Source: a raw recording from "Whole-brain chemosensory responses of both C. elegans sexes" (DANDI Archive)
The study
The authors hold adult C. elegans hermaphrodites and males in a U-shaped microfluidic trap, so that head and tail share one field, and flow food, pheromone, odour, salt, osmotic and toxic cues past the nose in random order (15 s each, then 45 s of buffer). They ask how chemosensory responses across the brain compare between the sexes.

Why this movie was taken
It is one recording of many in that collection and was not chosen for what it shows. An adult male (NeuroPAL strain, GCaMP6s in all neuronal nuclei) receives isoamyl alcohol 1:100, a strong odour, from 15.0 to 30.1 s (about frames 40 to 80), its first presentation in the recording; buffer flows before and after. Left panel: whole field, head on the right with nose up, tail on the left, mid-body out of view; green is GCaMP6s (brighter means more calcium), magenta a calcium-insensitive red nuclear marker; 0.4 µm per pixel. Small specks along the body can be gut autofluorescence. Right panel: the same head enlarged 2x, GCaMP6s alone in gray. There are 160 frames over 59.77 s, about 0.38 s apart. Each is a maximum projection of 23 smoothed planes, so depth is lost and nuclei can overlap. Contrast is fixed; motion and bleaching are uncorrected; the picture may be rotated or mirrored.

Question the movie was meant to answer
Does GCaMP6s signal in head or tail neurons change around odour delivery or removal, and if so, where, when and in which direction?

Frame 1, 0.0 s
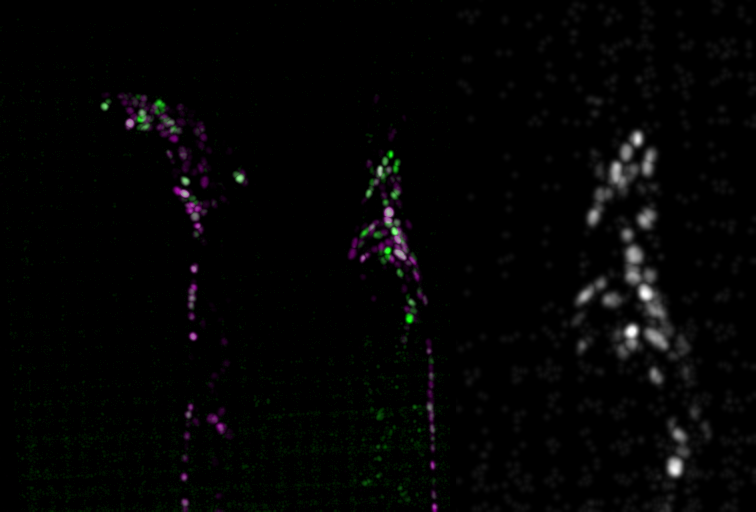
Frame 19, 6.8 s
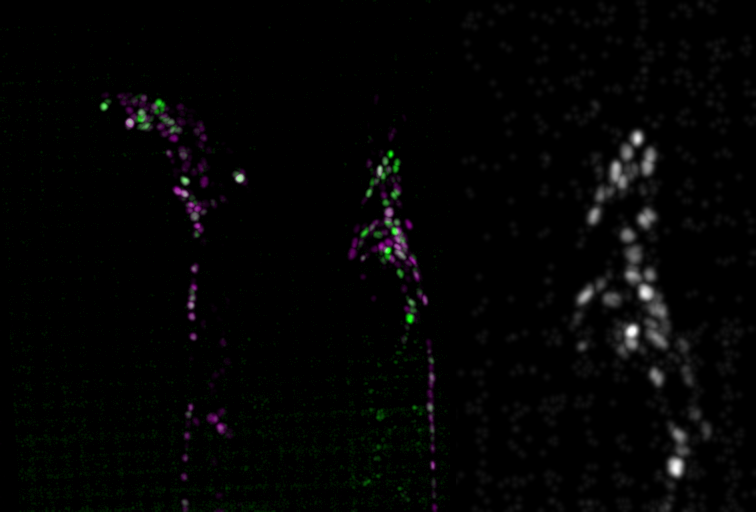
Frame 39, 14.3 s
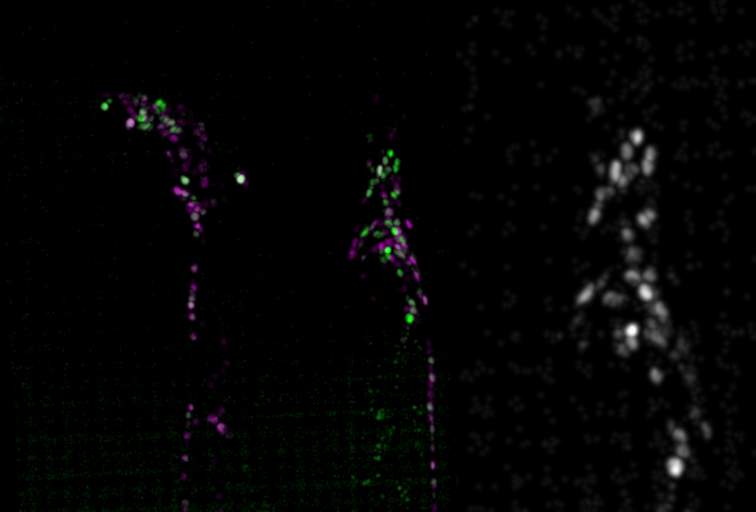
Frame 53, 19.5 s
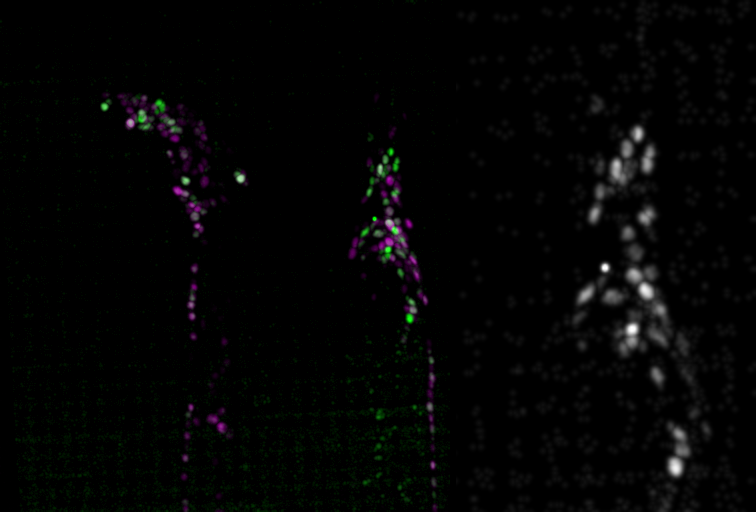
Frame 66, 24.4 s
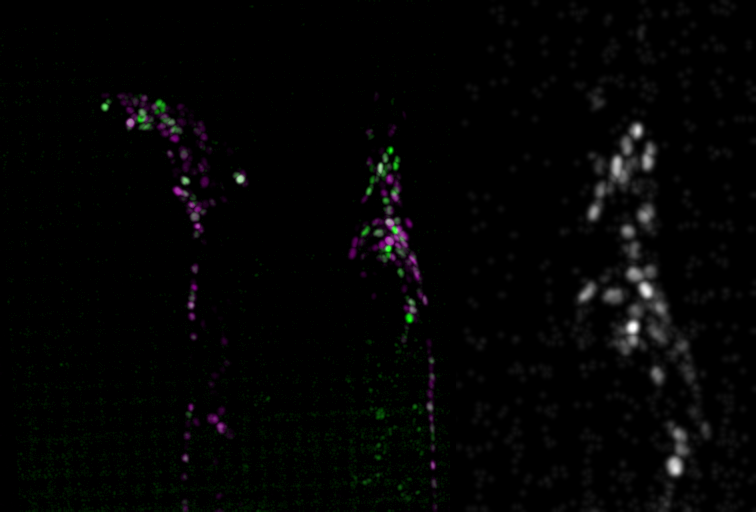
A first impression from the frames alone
The calcium-insensitive marker carries the activity, and the GCaMP6s channel looks like static, cell-specific expression. Seen: the large, smooth, cell-by-cell changes locked to odour onset and removal are in the marker channel. The brightest GCaMP6s nuclei stay flat for 60 s. The GCaMP6s channel is also strong in a fixed subset of nuclei and weak in the cord, whereas the marker shows the cord evenly. Established: an inert protein should not follow an odour, and NeuroPAL fluorophores are expressed in fixed subsets of neurons. Inference: the channels are exchanged, and the GCaMP6s-labelled signal may be a NeuroPAL colour. One fact resists a pure exchange: the midline nucleus ahead of the ganglia loses nearly half its signal in the GCaMP6s channel too, so there is some bleed-through or real GCaMP6s there.

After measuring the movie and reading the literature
Activity and marker colours appear swapped in recordings
In six of six worms examined, the colour described as an unchanging red marker varies more than the colour described as the calcium sensor (30 versus 8 of 120 bright nuclei change by over a quarter), so the two channels were probably exchanged in labelling or rendering, although this could not be checked in the raw file.

First, what could not be done or failed. Channel order and filters could not be read: the record leaves indicator and wavelength blank, and the source paper was not found. And the claim that the changes are odour-locked fails as a generality: in the main movie a sham boundary in buffer gives as many marker changes as the real one (18 v 17 of 106 nuclei), and real clearly exceeds sham in only two of the other five.

What stands is which colour carries the dynamics. A calcium sensor should fluctuate, spontaneously or with a cue, and an inert nuclear protein should not. In six of six worms the reverse is seen: 30 of 120 bright marker nuclei change by over 25% between buffer and stimulus, against 8 of 120 bright nuclei in the channel called GCaMP6s. In this male some are plainly timed to the odour: one nose-ward nucleus goes from 0.78 to 8.85 display-derived units and back to 0.86, with half-rise at 17.3 s, and three more rise by 18.4 s. At the first, the supposed sensor gains 0.14.

Correcting drift did not remove this, and frames are not repeated. The clips are maximum projections: overlap of nuclei could blur or hide changes and distort slopes, and display clipping of magenta hides part of its changes, but neither would make one channel jump 11-fold and reverse while the other stays. Raw planes were not available to check.

Green follows strong magenta changes at about 4-6% of their size. With the other channel regressed out and noise matched, 60 of 120 marker nuclei but 16 of 120 green ones keep time structure. Leakage of a green sensor into a static red or orange channel would do this; it is inferred, not shown. Against a pure exchange, eight bright green nuclei change by more than a quarter at above-median slopes (0.075-0.168), some with leftover structure; and where both channels are bright the main movie is nearly even (10 of 18, though 99 of 132 overall). Some calcium signal in green is therefore not excluded.

The nucleus that dims in both channels is real. It starts at display white in magenta, so leakage can account for it; a small shift cannot be ruled out.

The nearest opened paper lists CyOFP with 488 nm light at 589-625 nm, one candidate for the fixed green pattern; the pixels do not identify it. An exchange of labels is about 90% likely, and whether it lies in the raw file or in movie making is unknown. It says nothing new about the worm, but the gray head panel of these six clips should not be read as calcium without checking.

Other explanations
1. Mixture: channels exchanged or not, with real calcium signal in both (about 7%). For: eight green exceptions with above-median slopes and residual structure; 16 of 120 green nuclei keep residual structure. Against: exceptions follow magenta's sign and correlate 0.88-0.97 with it.
2. Labels right; motion or focus changes the marker (about 2%). For: block drift up to about 22 px across movies, and sham changes as frequent as real ones in the main movie. Against: drift was corrected; at (389,177) magenta rises about 11-fold while green hardly moves, and a focus shift should scale both channels of one nucleus.
3. Labels right; GCaMP leaks into the marker (under 1%). Against: the smaller change would then be in the marker; among large responders the median raw change is at least 16 times larger in the marker in all six movies.
4. Bleaching, or repeated or spliced frames (under 1%): changes are two-way and reversible in the named nuclei; no duplicates.
5. Red photoconverted GCaMP (under 1%): would not remove calcium signals from green. Lead from an abstract only (PMC4575167).

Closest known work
Nearest opened: PMC8367385 (passages): NeuroPAL on a spinning disk; CyOFP seen with 488 nm excitation and 589-625 nm emission, tagRFP-T with 561 nm and the same filter. Same: static reference proteins that could be the green channel. Differs: other data, no channel swap.
PMC12124738 (opened, passages): GCaMP6s against static RFP; CyOFP1, mTagBFP2 and mNeptune2.5 'variably expressed', bandpass filters used against crosstalk. Differs: no swap.
PMC11228852 (opened, passages): every neuron has GCaMP6s, tagRFP-T and some combination of tagBFP2, cyOFP and mNeptune.
PMC13661047 (opened, passages): NeuroPAL-GCaMP6s head imaging with ON and OFF cells; also reports neurons only weakly related to stimulus.
PMC12637446 (opened, passages): GCaMP6s/mNeptune strain with CyOFP landmarks.
PMC4575167 (not opened): GCaMP photoconversion.
Left as new: only a probable labelling error in these clips; nothing biological.

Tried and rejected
Whole-field registration missed head motion and was replaced by block registration. Range over all peaks is inflated by noise in dim green nuclei: median 0.45 green v 0.29 marker in the main movie, which taken alone goes against the reading; the brightest 20 were used instead. First crosstalk slopes used the wrong magenta scale and clipped pixels; corrected in a check. The first residual comparison was not noise-matched; matching lowered the marker values from 0.41-0.64 to 0.22-0.37. General stimulus locking failed the sham test in the main movie. The right-panel trace at (389,177) is contaminated by a neighbour. A guessed paper id gave an unrelated article.

